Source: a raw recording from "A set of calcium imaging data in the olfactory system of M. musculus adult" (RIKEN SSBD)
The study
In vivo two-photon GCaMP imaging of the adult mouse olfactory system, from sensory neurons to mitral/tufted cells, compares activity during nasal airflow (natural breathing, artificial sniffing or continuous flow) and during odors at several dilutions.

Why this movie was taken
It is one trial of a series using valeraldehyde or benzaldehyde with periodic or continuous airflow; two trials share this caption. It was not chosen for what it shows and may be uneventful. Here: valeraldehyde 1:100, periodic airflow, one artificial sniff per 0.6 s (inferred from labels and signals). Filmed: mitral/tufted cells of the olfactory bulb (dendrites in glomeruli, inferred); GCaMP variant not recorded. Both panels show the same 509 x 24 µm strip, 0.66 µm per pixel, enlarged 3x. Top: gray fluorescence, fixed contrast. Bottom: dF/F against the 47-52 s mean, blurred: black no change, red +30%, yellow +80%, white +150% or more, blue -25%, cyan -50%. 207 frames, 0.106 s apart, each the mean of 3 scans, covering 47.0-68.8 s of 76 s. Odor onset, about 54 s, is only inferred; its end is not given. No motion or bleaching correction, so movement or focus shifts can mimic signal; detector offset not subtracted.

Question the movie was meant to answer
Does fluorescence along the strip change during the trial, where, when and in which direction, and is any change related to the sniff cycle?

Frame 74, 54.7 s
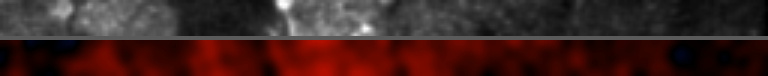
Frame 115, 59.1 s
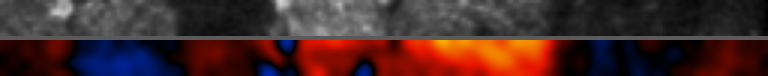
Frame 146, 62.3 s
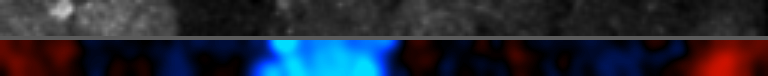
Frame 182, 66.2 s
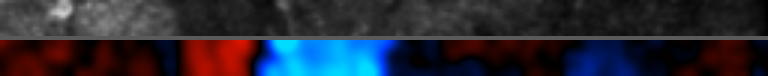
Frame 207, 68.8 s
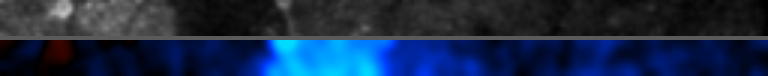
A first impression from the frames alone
Long, odor-specific depression far below baseline after an excitatory response. After its last odor crest, the tuft falls within sharp borders to about 45-48% below its airflow-only mean and stays depressed to the end, over 7 s. The fourth glomerulus was excited at least as strongly and returns to near baseline. From the notes, the fall recurs in all four valeraldehyde trials examined, but not as a lasting fall after benzaldehyde, which also excites this glomerulus. Excitation alone therefore does not predict it. Candidate causes are receptor-neuron adaptation or depolarization block, presynaptic inhibition of axon terminals, or direct dendritic inhibition. The choice among these is inference.

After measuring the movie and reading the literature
Smell response leaves one glomerulus dim for seconds
In all four trials with one odor, a single glomerulus in a mouse's olfactory bulb fell far below its resting brightness for several seconds after the odor, and in the two of these trials with pulsed air it nearly stopped following the sniffs; the cause was not tested.

Cause first: it was not tested. Sensory axons were not filmed, no drug or graded dose is available, and all trials seem to come from one strip in one mouse.

What is seen is robust. Before odor, the second glomerulus (G2) is bright because it rises and falls with each artificial sniff. Valeraldehyde drives it to more than twice that level. After the last odor crest it drops well below its normal between-sniff troughs, to 0.29-0.36 of baseline against 0.64. This happens in 4 of 4 valeraldehyde trials and 0 of 2 benzaldehyde trials; benzaldehyde gives only a brief dip in one and a rise in the other.

In the two valeraldehyde trials with pulsed air, the sniff rhythm also falls to about a tenth of its size, and to about a third or less of its value relative to local brightness, so the change is more than dimming. After four to five seconds, crests climb out of a low floor with the same timing and reach half to two thirds of normal size. So the depression is already lifting when the clip ends.

Movement, bleaching and averaging are poor explanations: neighbours in the same averaged frames keep brightness and rhythm, and the next trial starts from the same baseline. Contrast and black level do change the quoted percentage, and a local focus change is not strictly excluded.

There is a mirror case. After benzaldehyde the left glomerulus falls to about 0.6 of baseline in 2 of 2 trials; after valeraldehyde in 0 of 4. The after-effect therefore belongs to a glomerulus-odor pair.

Adaptation of the receptor neurons is my preferred reading, at about even odds. Habituation can reflect weaker peripheral input (PMC4585128), and suppressed mitral/tufted signals often accompany reduced glutamate (PMC8059884). Several results speak against a simple version. Merged or declining responses do not always lead to a fall. Rhythm also weakens in G3 without a lasting fall after benzaldehyde. The left glomerulus regains its rhythm shifted by about 160 degrees and larger than before. Late valeraldehyde sniffs still excite G2. Inhibition inside the glomerulus, lingering odor and a cell after-potential remain possible. Depolarisation block is unlikely.

The source paper could not be opened, and its Figure 8 or S8 may show these traces. Adaptation and suppression below baseline are known; the nearest paper opened is PMC8059884. What is left is the seconds-long, pair-specific fall with near loss of the airflow rhythm, not found in the passages read. I rate it a new case of a known kind.

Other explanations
Inhibition within the glomerulus, including GABA-B action on axon terminals, about 27%. For: seconds long and confined to one glomerulus; the larger early response could recruit it. Against: late odor sniffs still pass strongly half a second before, and G2 does not fall lastingly after benzaldehyde although late crests are as large (1.98 versus 1.76-1.82). Not excluded.

Lingering odor blocking or inhibiting the receptor, about 10%. For: pair-specific, and the shifted rhythm of G1 and G3 after benzaldehyde suggests odor may linger. Against: the same odor strongly excites G2 at full strength. Not excluded.

After-hyperpolarisation of mitral/tufted cells, about 8%. For: follows the largest response. Against: seconds long, uniform over the patch; G1 falls below baseline while benzaldehyde is still on. Not excluded.

Lateral inhibition as main cause, about 2%: neighbours are near baseline during the fall. A separate event, G1 falling to 0.8-0.9 during valeraldehyde and recovering within about 1 s, may be lateral inhibition or antagonism.

Depolarisation block, about 1%: late sniffs still evoke large crests and calcium then falls.

Motion, focus, bleaching or processing, about 2%. Each strip is a lateral excerpt averaged over 3 scans, smoothed and contrast-scaled. These apply equally to neighbours that keep brightness and rhythm in the same frames, so they cannot make a local fall. They do affect its percentage. Saturation of 2-4% of G2 pixels early in the odor may exaggerate merging. G2 texture correlation drops to 0.68-0.81 while the left side stays at 0.97-0.98, so a local focus change is not strictly excluded; no axial trace or inert dye exists. Motion is less well excluded for the G1 fall (left texture 0.66 and 0.81).

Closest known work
Nearest: PMC8059884 (opened, passages): glutamate and calcium in mitral/tufted cells. Same: adapting responses, and suppression below baseline often matched by less glutamate. Differs: suppression was scored only to 0.5 s after odor; the passages do not describe a seconds-long fall with loss of airflow rhythm. That, in one glomerulus per odor here, is what is left as new.

PMC4585128 (opened, passages): 30 s of odor lowers later mitral/tufted glomerular odor responses for minutes, attributed to receptor neurons. Differs: tests odor responses, not resting activity.

PMC7198493 (opened, passages): odor and mechanical stimuli share a cAMP pathway; neurons lacking OMP are silenced by repeated stimulation. Differs: mutant cells; heterozygous cells kept firing during repeated odor.

PMC7378796 (opened, passages): odor-free sniff-locking attributed partly to mechanosensation. No post-odor loss in the passages.

PMC7335155 (opened, passages): antagonism in receptor neurons in mixtures; bears on a rival.

PMC3578271 (opened, passages): OFF and inhibited responses in juxtaglomerular cells; other cells.

PMC6597857, PMC3610170, PMC7073388, PMC11908152 (opened, passages): no matching result found. PMC4219419 (opened): no match to the search words.

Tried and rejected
Lateral drift, bleaching and clipping were checked and do not explain the G2 fall. Early automatic odor-end times for benzaldehyde were about 2 s late, so later values use the last odor crest. Three predictors were tried and rejected as sufficient: large late crests, merged early responses, and decline during the odor; each has counterexamples. A combination might fit but would be chosen after seeing the data. My earlier general claim that rhythm returns at unchanged phase is narrowed to G2 after valeraldehyde, because G1 in trial 66 returned about 160 degrees shifted. G3 in 66 was also shifted, while G2 in that trial shifted by about 25 degrees; one trial, possibly lingering odor.

